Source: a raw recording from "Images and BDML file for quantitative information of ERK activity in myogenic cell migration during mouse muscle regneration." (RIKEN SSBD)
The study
Hindlimb muscle of live mice was injured with cardiotoxin and imaged by two-photon microscopy. At 3 days, mice were filmed before and after DMSO, a MEK inhibitor or a CDK inhibitor, to compare myogenic cell behaviour.

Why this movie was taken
It is one of many recordings, the untreated baseline of a R26R-EKAREV/Pax7-CreERT2 mouse later given the CDK1/2 inhibitor roscovitine (inferred from file names). No injection occurs within it. Green: nuclei of Pax7-lineage myogenic cells (satellite cells and progeny) carrying EKAREV-NLS; CFP and FRET are summed, so brightness does not report ERK activity. Magenta: tdKeima in non-recombined cells, mainly myofibres. Both may include autofluorescence and bleed-through. Nine frames, about 5 min apart, 0 to 40 min, excerpted from a longer session; 0.795 µm per pixel, field about 480 µm wide. Each frame projects an 80 µm stack (green maximum, magenta mean), so depth is lost. Files join at frames 5 and 7, where focus or brightness can step. Sideways drift was removed; depth drift and tissue deformation remain, so nuclei can fade, appear or shift together.

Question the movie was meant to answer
Before any drug, do myogenic nuclei in injured muscle move, change shape or divide, and if so how and where?

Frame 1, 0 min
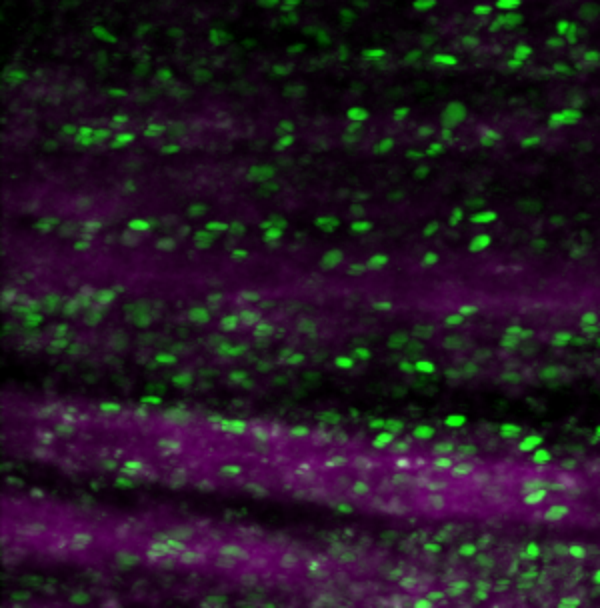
This is mouse hindlimb muscle three days after cardiotoxin, which destroys myofibres but largely spares their basal lamina and satellite cells. In other studies of this injury, activated satellite cells become myoblasts that proliferate and travel along the leftover laminar sleeves ("ghost fibres") before fusing into new fibres. ERK and CDK1/2 signalling support motility and cell-cycle progression, so this undrugged recording sets the baseline for roscovitine.

The Pax7 lineage has already expanded: hundreds of EKAREV-NLS nuclei crowd the tissue, far more than the sparse satellite cells of resting muscle. Most nuclei are oval, about 15 µm long, and lie in rows roughly parallel to the fibre axis, as expected if sleeves or fibre surfaces guide the cells. tdKeima is patchy, with the strongest bands in the lower half, probably surviving fibres or their remnants, and nuclei line or overlie them. Pale spots with both signals may be autofluorescent debris or phagocytes.

Many nuclei sit in close pairs, which could be recent daughters, neighbours, or cells stacked in depth. One rounded, dimmer profile in the upper right, about 20 µm across, may be a mitotic cell whose reporter has spread into the cytoplasm after nuclear envelope breakdown. Later frames must test this, as one frame shows neither movement nor division.

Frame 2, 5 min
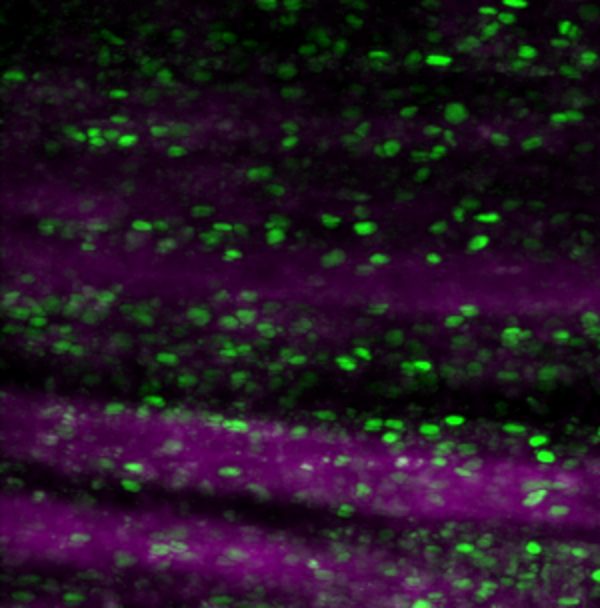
Some myogenic cells now appear to move individually, mostly along the fibre axis, as expected if laminar sleeves or fibre surfaces guide them. Along the upper edge of the strongest tdKeima band, several bright nuclei advance about 5 µm to the right while a close neighbour and the fibre signal beneath barely move. Another bright nucleus near the top shifts about 5 µm left. These differences argue against whole-tissue drift alone and suggest crawling at roughly 1 µm/min, though local deformation could contribute, and smaller rightward shifts are common elsewhere.

The large rounded nucleus in the upper right neither elongates nor splits. It remains a mitotic candidate, but could simply be a large nucleus. No division is visible. One bright nucleus to its left fades sharply to a dim, blurred profile about 4 µm farther left, probably because its cell is moving out of the imaged depth. Several doubled outlines appear or merge, so some earlier "pairs" may be single nuclei displaced between optical slices or overlapping nuclei, rather than daughters.

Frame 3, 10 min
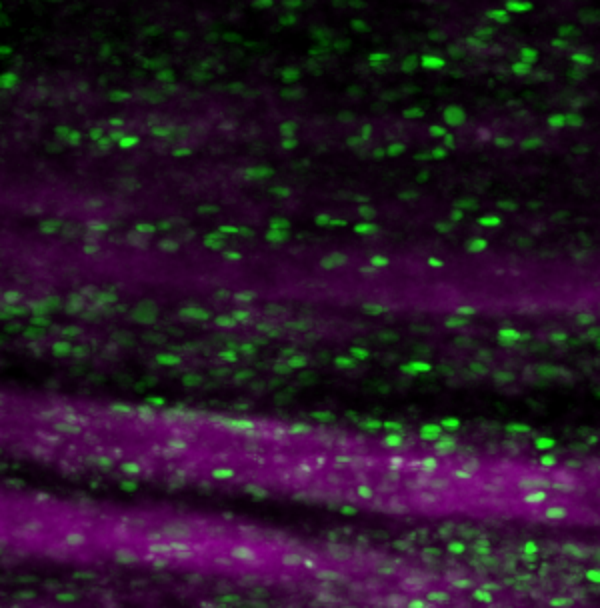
Myogenic cells keep making small shifts along the fibre axis, again in both directions. On the upper edge of the strongest tdKeima band, the bright nucleus near the right end, which also advanced at 5 min, moves about 5 µm right while another, some 70 µm to its left, moves about 4 µm left, and nuclei between or beside them move less. A nucleus within the band shifts about 8 µm left, and the bright one near the top continues left. Opposite moves under one guide fit individual crawling along a two-way track better than uniform drift. The rightward advance seen earlier is therefore not shared by all cells, though some keep their direction, and local deformation may still contribute.

The rounded upper-right nucleus stays round and undivided. At 10 min this still permits mitosis, but does not support it. A second large, dim round profile becomes clear at left of centre, possibly through a depth change. Near mid-band, one nucleus now looks doubled across the fibre axis, more likely overlap or slice displacement than division.

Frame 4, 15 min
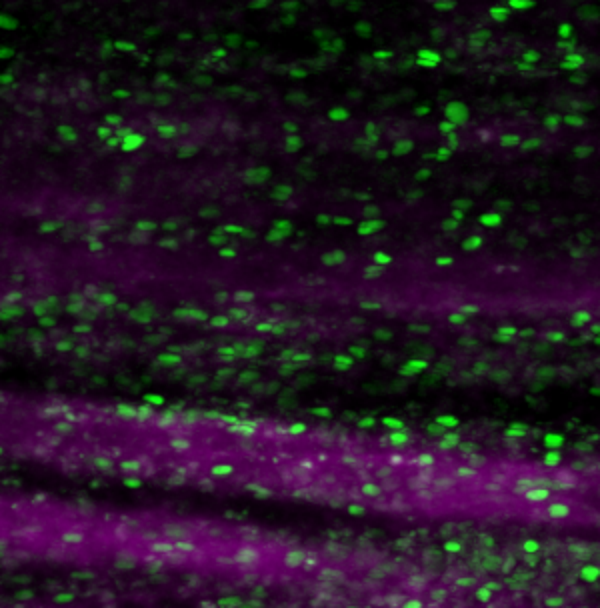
Individual myogenic cells keep moving along the fibre axis, and several now show some persistence. On the upper edge of the strongest tdKeima band, the bright nucleus near the right end gains another 7 µm or so to the right, its third such step, while the nucleus just below it moves about 3 µm. Farther left on this edge, one nucleus also makes its third rightward step, about 4 µm, while others shift slightly left. The bright nucleus near the top continues left. In the fainter band above, a small bright nucleus moves about 7 µm right and turns from tilted to flat along the axis, perhaps rotating or deforming as its cell crawls. That would be just over 1 µm/min.

A bright nucleus reappears to the left of the rounded one, about 15 µm left of where it stood at 0 min and in line with the dim profile seen since, so its cell probably left and re-entered the imaged depth while travelling. One nucleus on the band edge almost disappears, again more likely through depth change than reporter loss. New doubled outlines lie across the axis in many places at once, favouring slice displacement over division. The rounded upper-right nucleus remains undivided, so mitosis is still unproven.

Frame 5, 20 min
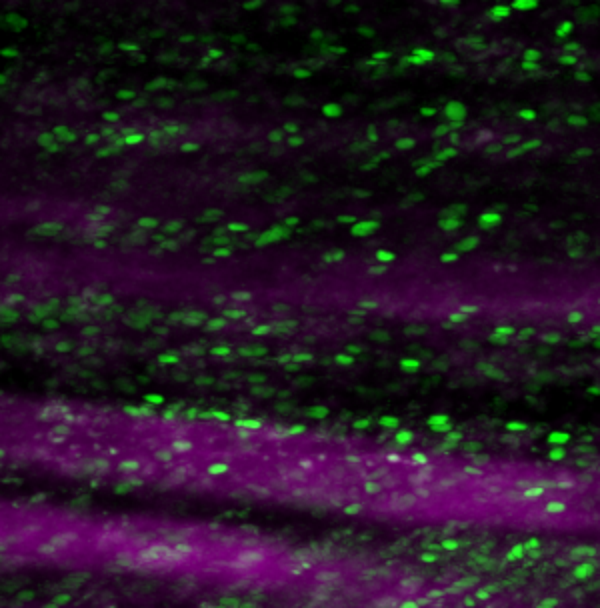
Myogenic cells keep moving along the fibre axis in both directions, and several tracks show sustained direction. On the upper edge of the strongest tdKeima band, the bright nucleus near the right end advances another 4 µm or so to the right, its fourth such interval. The nucleus just below it now keeps pace, while two within the band move 2 to 3 µm left. Farther left, a bright edge nucleus moves roughly 7 µm left, and a nearby one that has stepped right since the start goes about 4 µm farther. Tissue deformation may contribute, but such mixed motion among neighbours fits individual crawling, mostly near 1 µm/min.

At lower right, new tilted profiles sit beside what was one compact bright nucleus. Division is possible, but tissue slipping during the scan at this file join is likelier, because nuclei in several places slant the same way and a pale two-signal spot, which cannot have divided, also doubles. A bright nucleus appears to the right of the rounded one as another about 18 µm farther right disappears. This could be one fast cell or two cells changing depth. The rounded upper-right nucleus remains undivided, so mitosis is still unproven.

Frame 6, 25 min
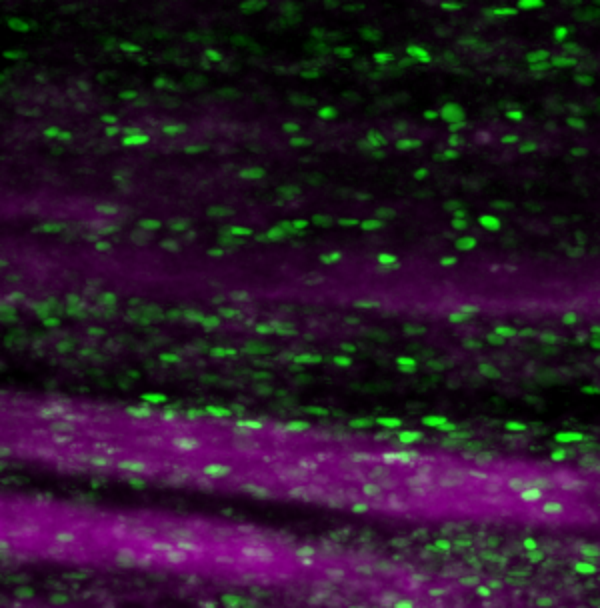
The lead myogenic cell on the upper edge of the strongest tdKeima band keeps crawling right, for a fifth interval, by about 8 µm. It is not alone in holding a direction: another edge nucleus to its left has also stepped right every interval, and the bright nucleus near the top has always gone left. The nucleus below the lead, which had kept pace, now moves only about 1 µm, and a further edge nucleus is still. The bright nucleus right of the rounded one moves about 10 µm left, and one near the band's upper margin about 12 µm left, so some cells exceed 2 µm/min. Two nuclei within the band drift 2 to 3 µm left.

The lead nucleus lengthens from roughly 16 to 22 µm. Traction along a narrow track could stretch it, but many nuclei lengthen in this frame, so motion during scanning probably accounts for part.

At lower right, the tilted profiles are replaced by one compact nucleus and a dim neighbour, which weakens the division reading at 20 min. In the lower bright tdKeima band, a long profile now reads as two nuclei end to end along the fibre axis, about 12 µm apart. They could be daughters, but no rounded stage preceded them and the profile had an uneven shoulder from the start, so overlapping cells are at least as likely. The rounded upper-right nucleus remains undivided.

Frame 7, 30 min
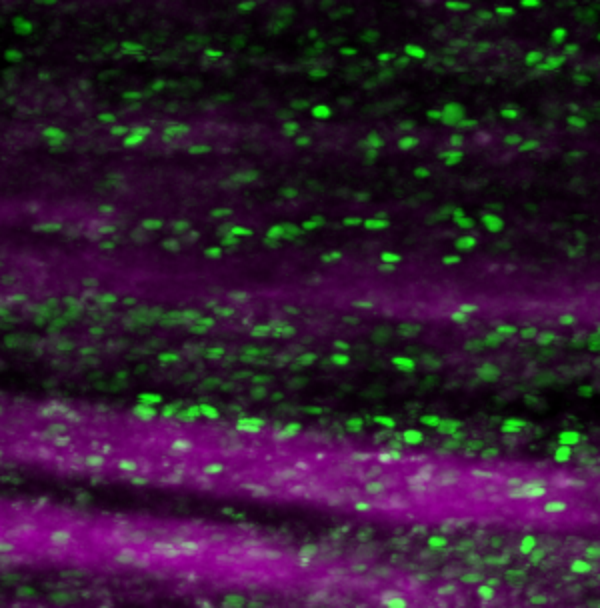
The lead myogenic cell on the upper edge of the strongest tdKeima band stops after five rightward intervals. Its nucleus stays within about 1 µm of its last position, while the one just below gains roughly 4 µm and the other persistent edge nucleus, to its left, again steps about 4 µm right. Crawling is therefore probably intermittent in some cells, which pause independently along a shared track. Farther left on this edge, several nuclei move 3 to 6 µm left, but nuclei inside that part of the band mostly shift the same way, so local deformation explains part of it. Beneath the lead cell, two in-band nuclei instead shift 2 to 3 µm right. In the fainter band above, two neighbours move about 3 to 4 µm right.

The lead nucleus also shortens to about 16 µm and thickens, but nuclei across the field become stouter or doubled at this file join. Traction stretching is thus weakened as a reading of the 25 min shape; slice displacement could explain both shapes.

The persistent edge nucleus looks rounder, which is too little to call mitosis. The end-to-end pair in the lower bright band stays about 13 µm apart. The rounded upper-right nucleus is unchanged after 30 min, making an ordinary, brief mitosis less likely. No division is shown.

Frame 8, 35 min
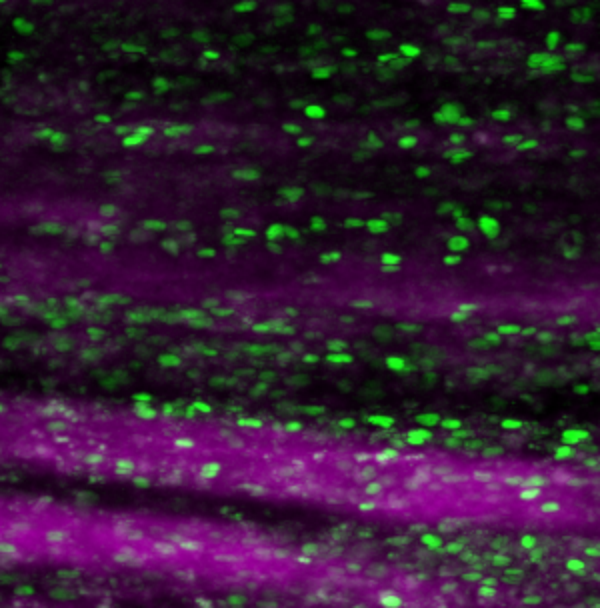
The lead myogenic cell on the upper edge of the strongest tdKeima band resumes crawling: its nucleus advances about 5 µm right while the one just below barely moves. Its stop at 30 min was thus a pause, which supports intermittent migration. The nucleus lengthens again to roughly 21 µm, as at 25 min, so stretching during movement is possible, but its stepped outline also fits slice displacement.

Farther left on this edge, one nucleus moves about 6 µm left and another 5 µm right. In the fainter band above, a nucleus shifts about 6 µm left past a stationary neighbour, and its dark centre may be a nucleolus or other reporter-poor region. Several bright nuclei nearer the top also move 4 to 7 µm left while others stay put. Such differences favour individual crawling.

The rounder edge nucleus from 30 min, the one that moved right, is now broader and lobed, but not separated into daughters. The rounded upper-right nucleus blends with a neighbour's outline. Neither shows division.

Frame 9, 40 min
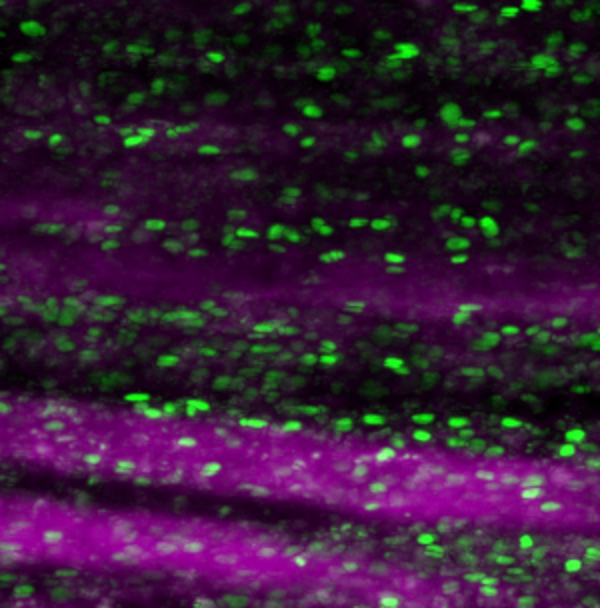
The lead myogenic cell on the upper edge of the strongest tdKeima band pauses again. Its nucleus holds position and shortens from about 21 to 16 µm, while the one just below moves roughly 3 µm right. Length has tracked movement for the last four intervals, but up to 20 min the same nucleus advanced 4 to 7 µm per interval while staying near 14 to 16 µm. Migration therefore does not require a stretched nucleus here, and scan or slice displacement remains a good explanation.

Farther left on this edge, two neighbouring nuclei separate, one moving about 5 µm right and the other 4 µm left, and the next one left moves about 6 µm left while others stay still. The persistent edge nucleus steps right for the eighth time. In the fainter band above, a nucleus moves about 6 µm right beneath the stationary, dark-centred one. These contrasts favour individual crawling.

The lobed edge nucleus is compact and single again, so its shape was not division. The end-to-end pair in the lower bright band widens to about 20 µm, both members having moved right; daughters or unrelated cells would look alike. The rounded upper-right nucleus is distinct and still undivided at 40 min, probably just a large nucleus. The untreated baseline is therefore two-way movement along the fibre axis, steady in some cells and intermittent in others, without a demonstrated division.

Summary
Three days after cardiotoxin, hundreds of Pax7-lineage nuclei occupy the injured muscle, mostly in rows along the fibre axis. In other studies, such cells proliferate and crawl along fibre surfaces or leftover laminar sleeves before fusing. Here the basal lamina is unlabelled, so guidance is inferred from alignment and motion.

From 0 to 40 min, many cells crawled along this axis in both directions. Of about 125 brighter nuclei that could be linked from start to end, roughly two thirds shifted more than 10 µm, in nearly equal numbers each way; the median was about 14 µm along the fibre axis and under 3 µm across it. On the upper edge of the strongest tdKeima band, the lead nucleus near the right end gained about 35 µm, pausing at 30 and 40 min, and the one just below it about 20 µm. Two nuclei lower down, within the band, ended only about 3 to 5 µm left.

Persistence was widespread. Another edge nucleus stepped right in every interval, about 31 µm in all; one near the top and one at lower right each went about 30 µm left, and one left of the rounded nucleus about 36 µm left, fading between 5 and 10 min. The fastest cells averaged about 0.9 to 1.1 µm/min, with single steps above 2 µm/min, while others hardly moved. In injured mouse foot muscle at the same stage, myogenic cells likewise follow straight paths along fibres and alternate movement with pauses (PMC12917047). No division was demonstrated.

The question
Partly answered. Movement is clear: myogenic nuclei travel individually along the fibre axis, both ways, before any drug. Comparing 0, 10, 20, 30 and 40 min shows this best, because near neighbours diverge by tens of micrometres, too much for shared drift. In an uninjured recording of the dataset the same measure of net shift was under 2 µm, and in another untreated injured mouse about 5 µm, so baselines differ between mice or fields.

Shape change is uncertain. The lead nucleus lengthened at 25 and 35 min and shortened at 30 and 40 min, but it advanced just as fast before 20 min without lengthening, and slice displacement or scanning distortion could do this.

Division was not proven. The candidates at 20 and 35 min resolved at 25 and 40 min. Two remain open: a long profile in the lower bright band that becomes two end-to-end nuclei at 25 min, and a dim round profile left of centre at 10 min that turns broad and grainy by 20 to 30 min. Either could be overlap. With 5 min sampling, lost depth and only 40 min, the movie cannot exclude divisions or give a division rate.

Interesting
1. Two edge nuclei right of centre approach between 0 and 10 min, overlap along the axis at 20 min and separate by 40 min, after travelling about 25 µm each in opposite directions. They probably passed on adjacent tracks, since the upper one seems to remain upper, but contact and reversal would look similar. Confidence is moderate. Sparse multicolour labelling, a laminin label and faster 3D imaging would decide.

2. Lying over a tdKeima-bright band did not visibly restrict movement: nuclei there had about the same median shift as those elsewhere, and one near the band's upper margin went about 45 µm left. Such cells may crawl on the surface of surviving fibres, or simply lie above or below them. Confidence is low, as projection hides depth and only about 20 in-band nuclei were followed throughout. Tracking all nuclei in 3D with membrane and laminin labels would test it.

3. The large round upper-right nucleus neither travelled nor divided, although smaller nuclei moved about 30 µm up to it or past its lower edge. It could be a cell in G2, a polyploid cell, or overlapping nuclei. That it persists is fairly certain; its identity is not. DNA content, a cell-cycle reporter and unprojected stacks would distinguish these.

